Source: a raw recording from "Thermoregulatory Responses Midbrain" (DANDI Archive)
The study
The depositors imaged neuronal calcium in the midbrain of larval zebrafish, one two-photon plane at a time, while a laser warmed the fish with randomly varying power and the tail was tracked.

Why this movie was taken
It is one of many planes and fish collected to relate neuronal activity to temperature; it was not chosen for what it shows. Fish 35, 7 days old, mitfa-/-, presumably head-fixed; plane 6 of 30 in a field labelled ventral midbrain, which can include adjoining cerebellum and hindbrain. Nuclear GCaMP6s (elavl3:H2B) makes each neuron's nucleus a dot that brightens as calcium rises; vglut2a-mCherry is not shown. Left: fluorescence. Right: rise above each pixel's 30th percentile, scaled by photon noise; speckle, movement or focus drift can also show. 168 frames, about 2.9 s apart (7 raw frames averaged), 0 to 490.3 s; 1.04 µm per pixel. Temperature is about 22 °C until 10 s, about 25 °C by 20-25 s, then fluctuates between about 25 and 27.7 °C (local peaks near 135, 225, 360, 390 and 410 s). Tail movement was logged in the 10 s bins starting at 30, 80 (slight), 130, 220, 240 and 380 s. Signal in the first seconds may reflect scan onset. Rigid drift was corrected; bleaching was not. Orientation may be rotated or mirrored.

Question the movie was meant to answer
Does nuclear calcium signal in this plane change over the recording, where and when, and is any change related to temperature or tail movement?

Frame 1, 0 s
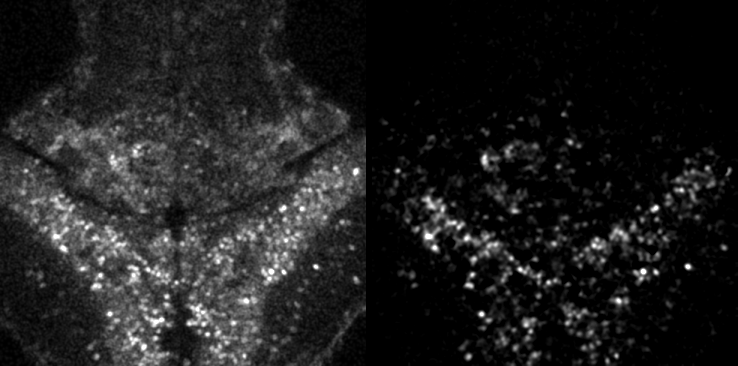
This plane cuts across neuronal populations on both sides of the brain midline. Each neuron carries GCaMP6s in its nucleus, so firing that admits calcium through voltage-gated channels should brighten that nucleus after calcium spreads inward. The signal decays over about 3.5-4.1 s in this kind of fish (PMC8154985), so it reports bouts of activity rather than single spikes. The two dense bands converging at the midline are most likely the cell-body layers of the optic tecta. Their flanking nucleus-poor areas would be tectal neuropil, where scattered nuclei fit superficial interneurons (PMC6418075). A dark curved boundary separates the tecta from a broader territory, probably cerebellum with adjoining rostral hindbrain, which narrows toward the tail. The bands therefore converge toward the snout.

Larval zebrafish are ectotherms: water temperature sets their body temperature, and they regulate it by swimming. In other work, heat-sensing neurons feed hindbrain circuits that shape swimming. The laser will test whether neurons here follow temperature, its changes or the tail movements.

The fish is still at about 22 °C, yet many tectal neurons already sit above their own low baseline, as does a cluster on one side of the cerebellar region. Heating cannot explain this. The neurons may be spontaneously active or responding to scan onset, while uncorrected bleaching would also make early frames look elevated. The next frames should show whether this elevation fades.

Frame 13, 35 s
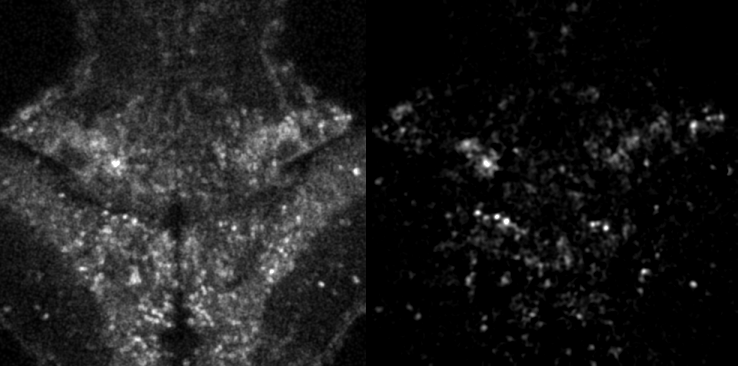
Most of the early elevation has gone within about 6-12 s, before warming could have taken hold. Neurons in both tectal bands dim together, which fits a brief response to scan onset decaying at the speed of nuclear GCaMP6s; a drop this fast and uneven makes slow bleaching a poor main explanation. A few neurons beside the rostral midline stay high until about 23 s, so they were probably active on their own schedule.

As the fish reaches about 25 °C, a different set rises. Neurons at both lateral edges of the cerebellar region brighten from 18-29 s, and a compact cluster on one side strengthens by 35 s. A row along the caudal edge of one tectal band, next to the cerebellum, appears by 29 s, joined by a few across the midline at 35 s. Warming drive is possible, and the tail movement logged in the bin from 30 s may add to the later part. However, the pattern of nuclei also changes across the plane, most at about 21 s during the fast initial warming, so warming may have shifted the tissue in depth and brought other neurons into focus.

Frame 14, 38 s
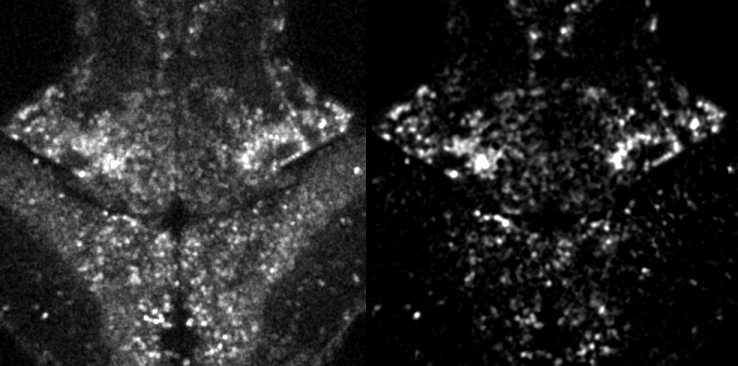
Within one 3 s step, neurons on both sides of the cerebellar region brighten together, from the lateral corners inward to the cluster that was already rising and a matching one across the midline. Nuclei in columns beside the hindbrain midline and along its edges also appear. The row at the caudal edge of one tectal band stays bright, while the outer parts of both bands show little rise.

A bilateral surge could be a shared volley tied to swimming, since tail movement was logged between 30 and 40 s. In other work, many cerebellar granule cells change their firing during swimming (PMC6374073). Warming is a poorer match: temperature reached 25.5 °C by 25 s and has since slipped to about 24.9 °C. But nuclei here also become crisper, the dark gap at the midline changes shape, and some isolated nuclei in the tectal neuropil fade as another brightens. The tissue has therefore probably shifted in depth, perhaps because the fish moved, bringing other neurons into the plane. Calcium should decay over seconds; a shift could persist or reverse abruptly.

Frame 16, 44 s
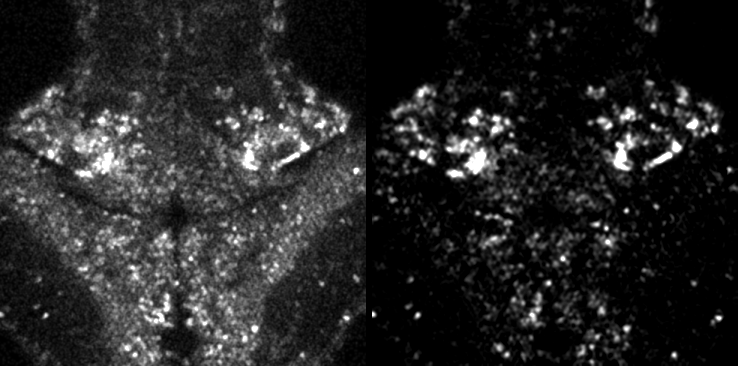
The two clusters in the cerebellar region stay bright on both sides rather than fading after the surge. More nuclei resolve caudal and medial to them, first mainly on one side at 41 s and then clearly on both by 44 s. Sustained or successive firing could do this, or slow nuclear calcium could be outlasting the movement logged before 40 s. Temperature, near a local low of 24.8 °C at 40 s, offers no obvious trigger.

A depth shift explains more of the pattern. The diffuse signal between the clusters thins as the nuclei sharpen, the columns beside the hindbrain midline nearly vanish by 44 s, and the bright row at the caudal edge of one tectal band dims by 41 s. Meanwhile, other isolated nuclei appear in the tectal neuropil and the dark midline gap becomes more compact. The plane is probably still sliding into a different layer of cell bodies, so these neurons cannot yet be called heat-responsive. Calcium may contribute, but the loss of some nuclei as others emerge is not evidence of inhibition.

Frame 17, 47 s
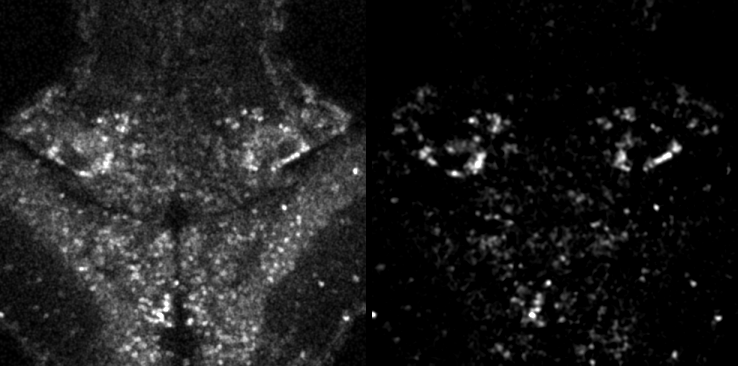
Neurons in both cerebellar clusters lose signal together within one 3 s step, as do those at the lateral corners, while much of the tectal population holds its level. The medial clusters fall to about 45% of their previous rise, which is what nuclear GCaMP6s would do once firing stops. The lateral corners fall further, to about a quarter, which is faster than calcium alone would allow. Temperature is rising through about 25.8 °C, so this drop is not a response to cooling.

The plane also seems to be sliding still. The centre of each cluster changes from packed nuclei to a smoother patch, probably neuropil, edged by cell bodies that stay bright, including the line along the rostral border on one side. In the tectal neuropil, one isolated nucleus disappears while another sharpens at the caudal edge of a band. A depth change explains these replacements better than silencing, so the dimming cannot be read as purely neural.

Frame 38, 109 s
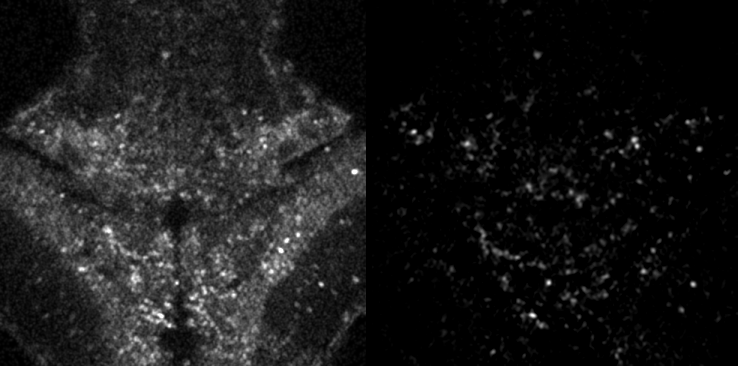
The bilateral cerebellar surge does not last: both main clusters have largely gone by 59 s, apart from a remnant of the rostral row on one side, which fades by 68 s. The fish stays warm throughout, so these neurons are not simply signalling sustained warmth. Scattered nuclei in the tectal neuropil return to their earlier pattern by about 56 s. A transient depth excursion, rather than the continuing slide suggested earlier, now fits better, with decaying calcium contributing.

A compact group on each side of the cerebellar region does not fade with the surge. Both were dark before warming and now stay raised throughout, which suggests sustained firing. One brightens further by 88 s while its surroundings change little, then settles back by 94-109 s. Slight tail movement in the bin from 80 s makes a motor link possible, but one event cannot establish it.

Neurons at the outer ends of both tectal bands brighten at 62-68 s and again, more weakly, near 88 s. Both rises come at the end of a cooling phase, with temperature lows at 65 and 85 s, so cooling may drive them.

By 100-109 s, an arc emerges in one band and more nuclei appear near its caudal edge. This slow, scattered change probably reflects renewed drift, although gradual recruitment remains possible.

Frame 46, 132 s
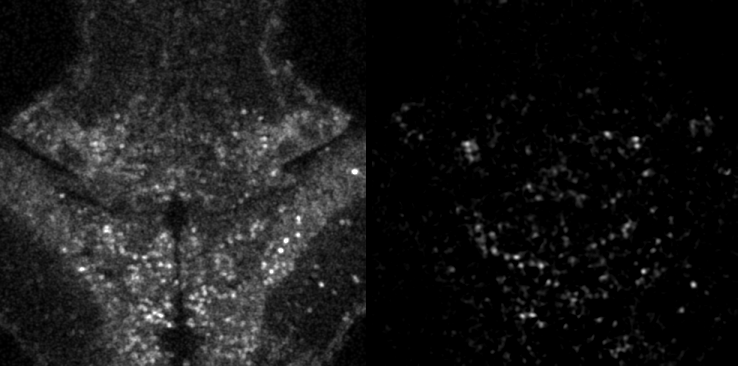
The plane seems to make another brief depth excursion and return. The arc of neurons in one tectal band breaks up by 117 s and is back by 129 s, now as separate nuclei. Such a swap and return fits tissue motion better than the gradual recruitment considered earlier.

Neurons at the outer ends of both tectal bands sharpen through 120-123 s and fade by 129 s. They rise as temperature falls from 27.0 °C at 110 s to 26.4 °C at 120 s, and fade as it climbs again. This is the third such match with cooling, so they may respond to falling temperature, although motion could exaggerate it.

Two compact groups, one on each side of the cerebellar region, remain raised throughout, strengthen by 117-126 s and then weaken, most clearly on one side, where a single dominant spot gives way to several fainter nuclei. No tail movement was logged from 110 to 130 s, so swimming is not needed for this rise. They peak near the 120 s temperature low and weaken as the fish warms toward 27.3 °C, so they do not track warmth or its rate of rise.

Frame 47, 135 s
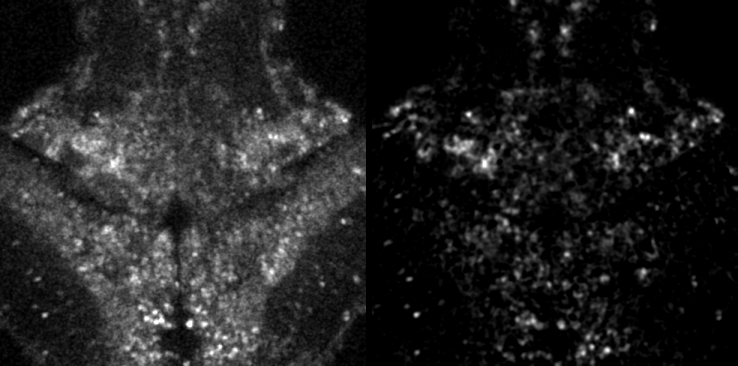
Neurons across both sides of the cerebellar region brighten within one 3 s step, from the lateral corners to the medial clusters, along with nuclei in paired columns beside the hindbrain midline. This closely resembles the 38 s surge, and both fall in bins with logged tail movement. Temperature is also near a local peak of 27.4 °C, but before the first surge it had been falling slightly, so movement is the more consistent partner. The warm peak could still have prompted the movement.

Movement could recruit these neurons through motor or sensory feedback, or push the brain to the same depth each time. Displacement clearly contributes: the arc of bright nuclei in one tectal band vanishes in the same step, faster than nuclear GCaMP6s would usually clear, and the scattered nuclei in the tectal neuropil switch to much the same set seen in the first surge. This strengthens the earlier suggestion that the fish's own movement shifts the plane. The brightest cerebellar spots may include real calcium, but this frame cannot separate it, or any heat response, from the change in layer.

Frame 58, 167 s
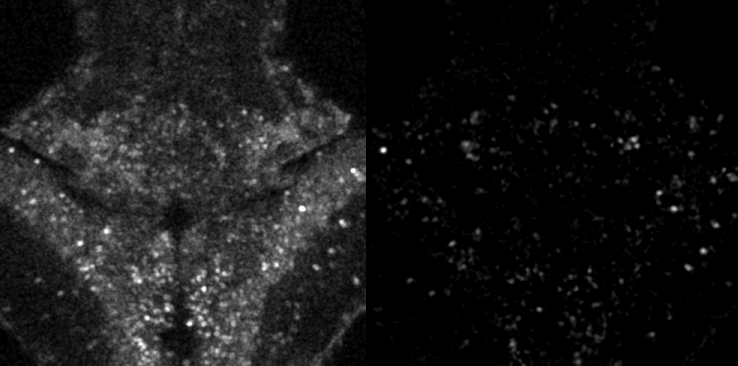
The surge gives way to a quieter state over about 25 s, in stages that help separate calcium from motion. It first spreads: at 138 s the cerebellar spots are slightly brighter still, and neurons in the middle of both tectal bands and beside the rostral midline brighten too. The hindbrain midline columns are then nearly gone by 141 s, somewhat faster than calcium decay alone, so the plane has moved again. Yet the brightest medial spot on each side of the cerebellar region stays in place through that change and fades by 147 s. That is plausible for nuclear calcium clearing after a bout near the movement or temperature peak, and makes some real activity more likely here.

The mid-band tectal neurons decline from 141 s; one on one side lasts until about 156 s. They could be responding late to the movement, but the layer change could also have exposed them. The outer ends rise more weakly, between about 141 and 156 s, as the fish cools from 27.4 to 26.4 °C, in keeping with the earlier rises during cooling.

The two compact groups that had been raised before the movement sink with the surge, then recover by 161-167 s without logged tail movement, so their firing does not need swimming.

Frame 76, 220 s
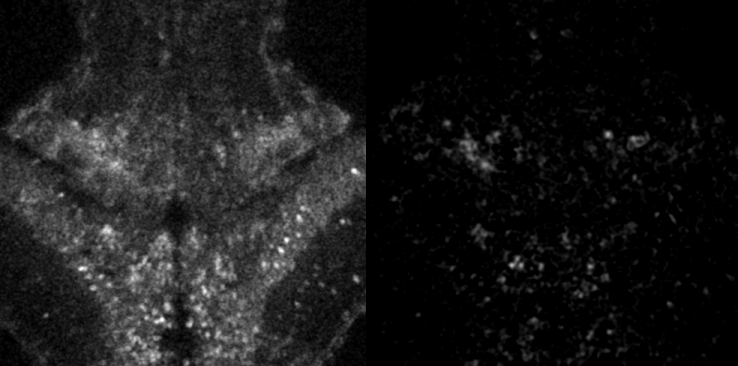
Compact groups of neurons on both sides of the cerebellar region stay active in place, rising and falling largely together. Both are raised around 176-179 s, slightly more on one side; both rise again at 203-217 s, more strongly on the other. Because they hold position while isolated nuclei nearby come and go, calcium entry during firing is a better explanation here than a depth shift alone. No tail movement was logged from 140 to 220 s, so this does not need swimming. Temperature is falling or low in both periods, so warming is not the likely drive; persistent spontaneous firing fits better.

Neurons at the outer ends of both tectal bands rise at 173-188 s and again at 208-217 s, and are nearly silent between 194 and 203 s. Each rise accompanies a fall in temperature to a low, 25.3 °C at 180 s and 25.4 °C at 210 s, and each ends on rewarming. These repeats without swimming strengthen the case that tectal neurons here respond to cooling.

At 220 s, as tail movement is logged, nuclei smear into elongated patches across the plane. The fish's movement probably displaced the brain during averaging, so the broader cerebellar signal is not evidence of recruitment.

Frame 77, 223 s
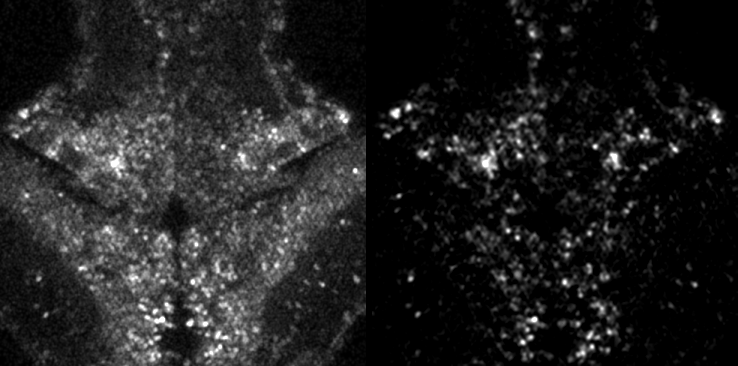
Neurons on both sides of the cerebellar region brighten for a third time in the same pattern: the lateral corners, a compact medial spot on each side, and nuclei along the hindbrain midline. All three surges fall in bins with logged tail movement. Two also lie near temperature peaks, but the 38 s surge did not, so movement remains the more consistent partner.

The smear at 220 s gives way to sharp nuclei in a different layer. The row of bright nuclei in one tectal band vanishes and isolated nuclei in the tectal neuropil are exchanged for much the same set as in the earlier surges, so the swimming fish probably pushed its brain to a similar depth again.

The paired medial spots stand out above their neighbours, and the one on one side lies where signal was already raised at 220 s. Calcium entry during a motor- or warming-related bout may add to the displacement there. Nuclei flanking the rostral midline gap also rise on both sides, but the layer change could expose them too.

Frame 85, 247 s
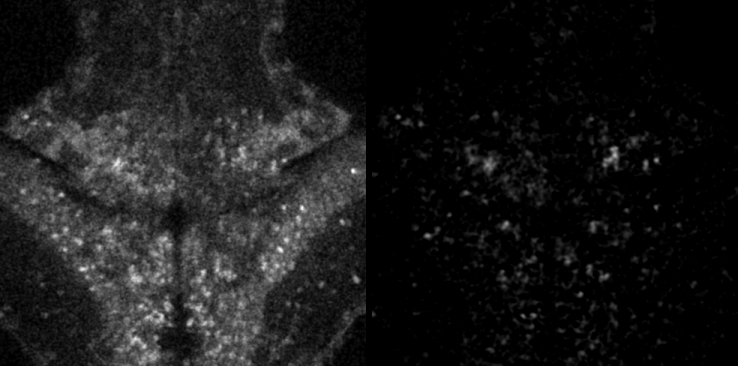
The third surge unwinds in stages, much like the second. The hindbrain midline columns are nearly gone by 226 s, somewhat faster than calcium decay alone, while the paired medial cerebellar spots hold their places and weaken by 232-235 s, as nuclear calcium clearing would allow. A short chain of neurons at the caudal edge of one tectal band brightens at 226 s and dwindles to one nucleus by 238 s; a small arc across the midline lasts from about 232 to 244 s. These could be delayed firing after movement or warming, or neurons exposed as the tissue settled back. The compact groups that had been active before the movement again sink and partly recover by 238 s.

At 247 s, in the next bin with logged tail movement, both medial cerebellar spots return, more weakly, while the hindbrain columns do not and the lateral corners barely rise. Temperature has just reached another local peak, 27.1 °C at 245 s, so warming and movement coincide here as well. Yet nuclei in the tectal bands blur at the same step, so displacement may produce some or all of this rise.

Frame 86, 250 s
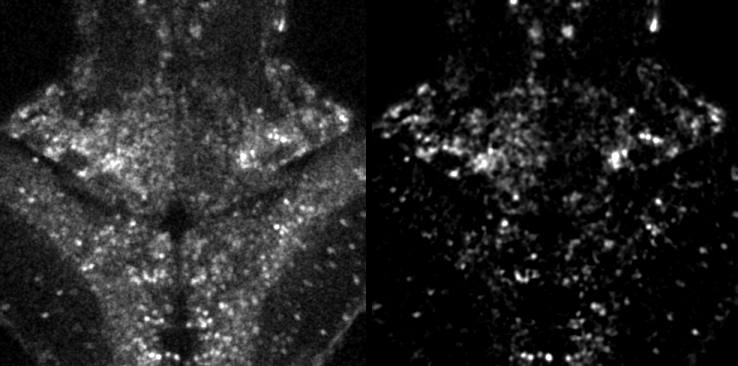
Neurons on both sides of the cerebellar region complete a fourth surge, now including the lateral corners and hindbrain midline nuclei that lagged at 247 s. It follows tail movement logged between 240 and 250 s, but also a temperature peak of 27.1 °C at 245 s. Three of the four surges now lie near warm peaks, and all four lie in movement bins. The similar 27.0 °C peak at 110 s brought neither movement nor a surge, so warmth may act here mainly by making the fish swim.

Much of the surge is probably still displacement. In the same 3 s step, the row of bright nuclei in one tectal band breaks up, isolated nuclei in the tectal neuropil are exchanged, and a line of nuclei sharpens at the rostral midline. The neuropil nuclei differ somewhat from those of the earlier surges, and the tissue between the medial cluster and the midline rises diffusely, more on one side, perhaps because the brain reached another depth or tilted.

The paired medial spots rose one frame before the rest and now intensify in place. That order fits calcium building in movement-related neurons, though partial displacement during averaging at 247 s could also reveal them first.

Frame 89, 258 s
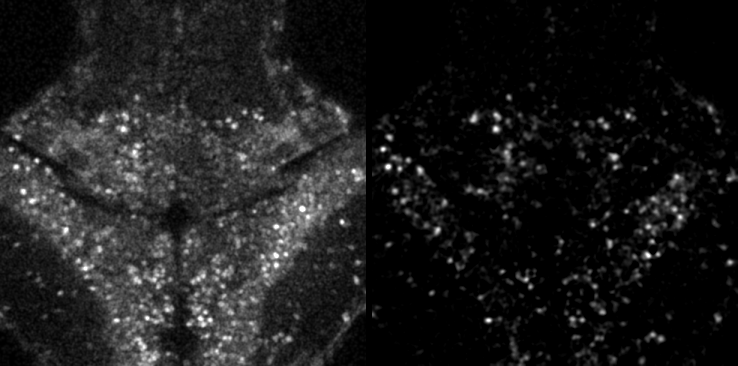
The fourth surge collapses within about 6-10 s as neurons along both tectal bands take over. The hindbrain midline columns lose almost two thirds of their signal by 252 s, somewhat faster than calcium clearing alone, so the tissue is probably settling back after the movement. The lateral corners decline more gradually. The paired medial cerebellar spots part ways: one has already broken into diffuse signal by 252 s and is almost gone at 258 s, while the other stays compact and fades more slowly. The slower one better fits decaying calcium. The two compact groups that had been active since the first surge fall almost to baseline.

Tectal neurons in one band rise from 252 s, followed at 255 s by those across the midline, and both remain raised at 258 s. A similar mid-band rise followed the second surge at 138-141 s, so delayed movement-related firing is possible. The outer ends join in as temperature falls from 27.1 °C at 245 s to 26.1 °C at 255 s, which fits their earlier rises during cooling. However, the dark boundary beside them also sharpens and new nuclei appear along the caudal side of the cerebellar clusters, so a return through the same layer could produce part of the sequence. A small arc beside the midline outlasts the surge through 255 s, then weakens, making brief activity there plausible.

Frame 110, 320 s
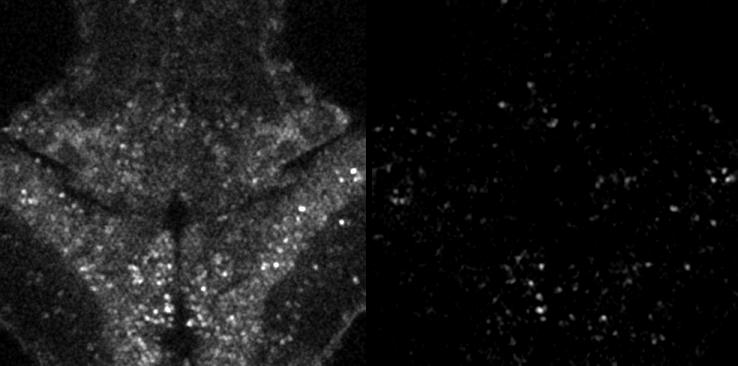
No fifth cerebellar surge is seen through 320 s, once the fish stops swimming. Temperature passed 27.0 °C twice in this interval, at 265 and 285 s, with no tail movement logged, so warmth alone does not produce the surges. The two compact groups that had stayed raised from about 50 s until the fourth surge do not return. Either their sustained firing has stopped or the brain has settled in a slightly different layer.

The tectum follows temperature more closely. Neurons at the outer ends of both bands fade by 270 s as the fish warms, partly return on one side at 276-279 s after it cools to 26.1 °C, and are quiet at 288 s just after the 285 s peak. They rise again on both sides at 299-302 s after cooling to 25.9 °C, fade by 308-311 s while temperature holds at 25.9 °C, and return at 320 s as it drops to 25.3 °C. Fading on a cool plateau suggests they respond to falling temperature rather than to low temperature itself, and they do not need swimming.

A small group beside the rostral midline, faint at 279 s, narrows to a few strong nuclei by 311-320 s, perhaps through sustained firing. However, the midline gap lengthens slowly meanwhile, so gradual drift in depth could contribute.

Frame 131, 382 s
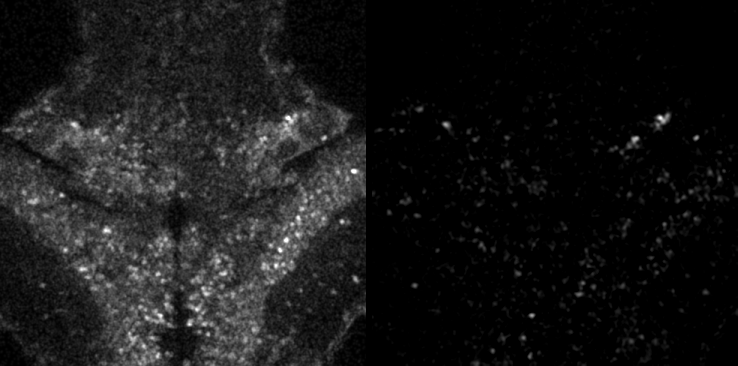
The fish passes the temperature peak near 360 s without a full surge, which weakens temperature alone as the cause of the earlier ones. The peak does coincide with smaller activity in the cerebellar region. A single spot on one side stands out at 361 s, a medial spot across the midline dominates at 364-367 s, and both sides are raised at 367-370 s. With no tail movement logged from 250 to 380 s, warming-related or spontaneous firing could drive them.

Neurons at the outer ends of both tectal bands rise at 346-352 s, as temperature reaches a low of 25.6 °C, fall silent by 361 s at the 27.3 °C peak, and rise again at 370-376 s as it drops to 25.7 °C. By 382 s, with rewarming, they have dimmed. This again follows cooling without swimming, although changes among nuclei elsewhere in the plane near 370 s suggest a depth shift may contribute.

By 382 s, in a bin with logged movement, the strongest medial spot has faded. Neurons farther caudal and lateral in the cerebellar region brighten instead, strongly on one side and weakly on the other. The stronger group was already faintly raised at 352 s, supporting recurrent activity, but movement or renewed warming could each explain its rise.

The rostral midline group noted at 320 s weakens by 329 s, so its firing, if real, was not sustained.

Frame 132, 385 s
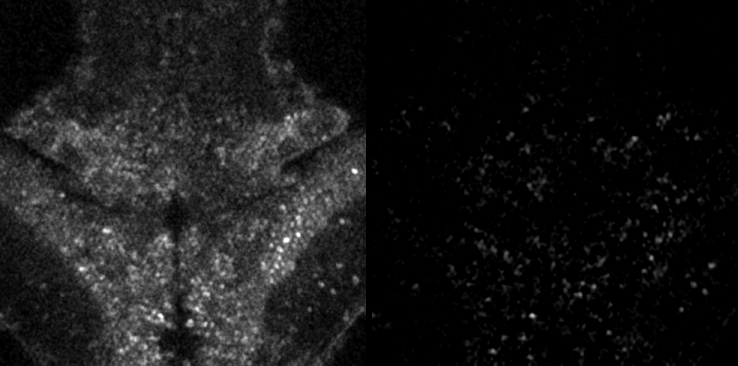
Neurons at the caudal and lateral side of the cerebellar clusters lose most of their signal within one 3 s step, strongest group and weaker counterpart alike. The stronger group still glows faintly in place at roughly 40% of its previous rise, close to what nuclear GCaMP6s would leave after a brief bout ends. The tissue changes with it: isolated nuclei appear beside one tectal band and row nuclei along that band sharpen. A small depth shift or tilt, probably from the fish moving, may exaggerate the drop.

The group dims with temperature at 27.4 °C, just before the listed peak near 390 s, so it does not simply track absolute temperature. Neurons at the outer ends of the tectal bands are also almost silent, as expected if they respond to cooling, because the fish has been warming since 375 s. The scattered weak rise elsewhere in the bands is more likely a changed layer than recruitment. No bilateral cerebellar surge has appeared yet, although the bin with logged movement runs to 390 s.

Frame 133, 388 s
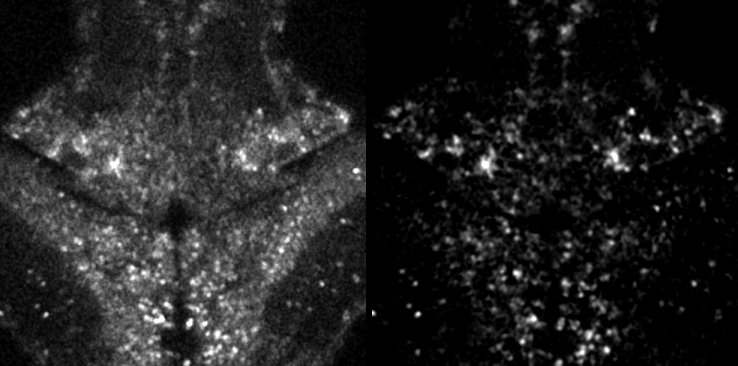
Neurons on both sides of the cerebellar region brighten in a fifth surge, completing the response that was missing at 385 s. The lateral corners, a compact medial spot on each side and the paired hindbrain midline columns rise together within one 3 s step. Every surge so far has come in a bin with logged tail movement, and only the slight movement near 80 s lacked one. Temperature is also near its 390 s peak, as it was near a peak in three earlier surges, but peaks at 110, 265, 285 and 360 s passed without one. Movement therefore remains the better partner, perhaps itself encouraged by warmth.

The row of bright nuclei in one tectal band dims as isolated nuclei appear in the neuropil beside the opposite band, in much the same arrangement as in the first three surges, so the fish has probably pushed its brain to the familiar depth again. Many nuclei flanking the rostral midline also rise on both sides, more widely than the outer bands; motor-related firing is possible, but the same displacement could expose them. The medial spots remain the likeliest to include real calcium, which slow fading in place would support.

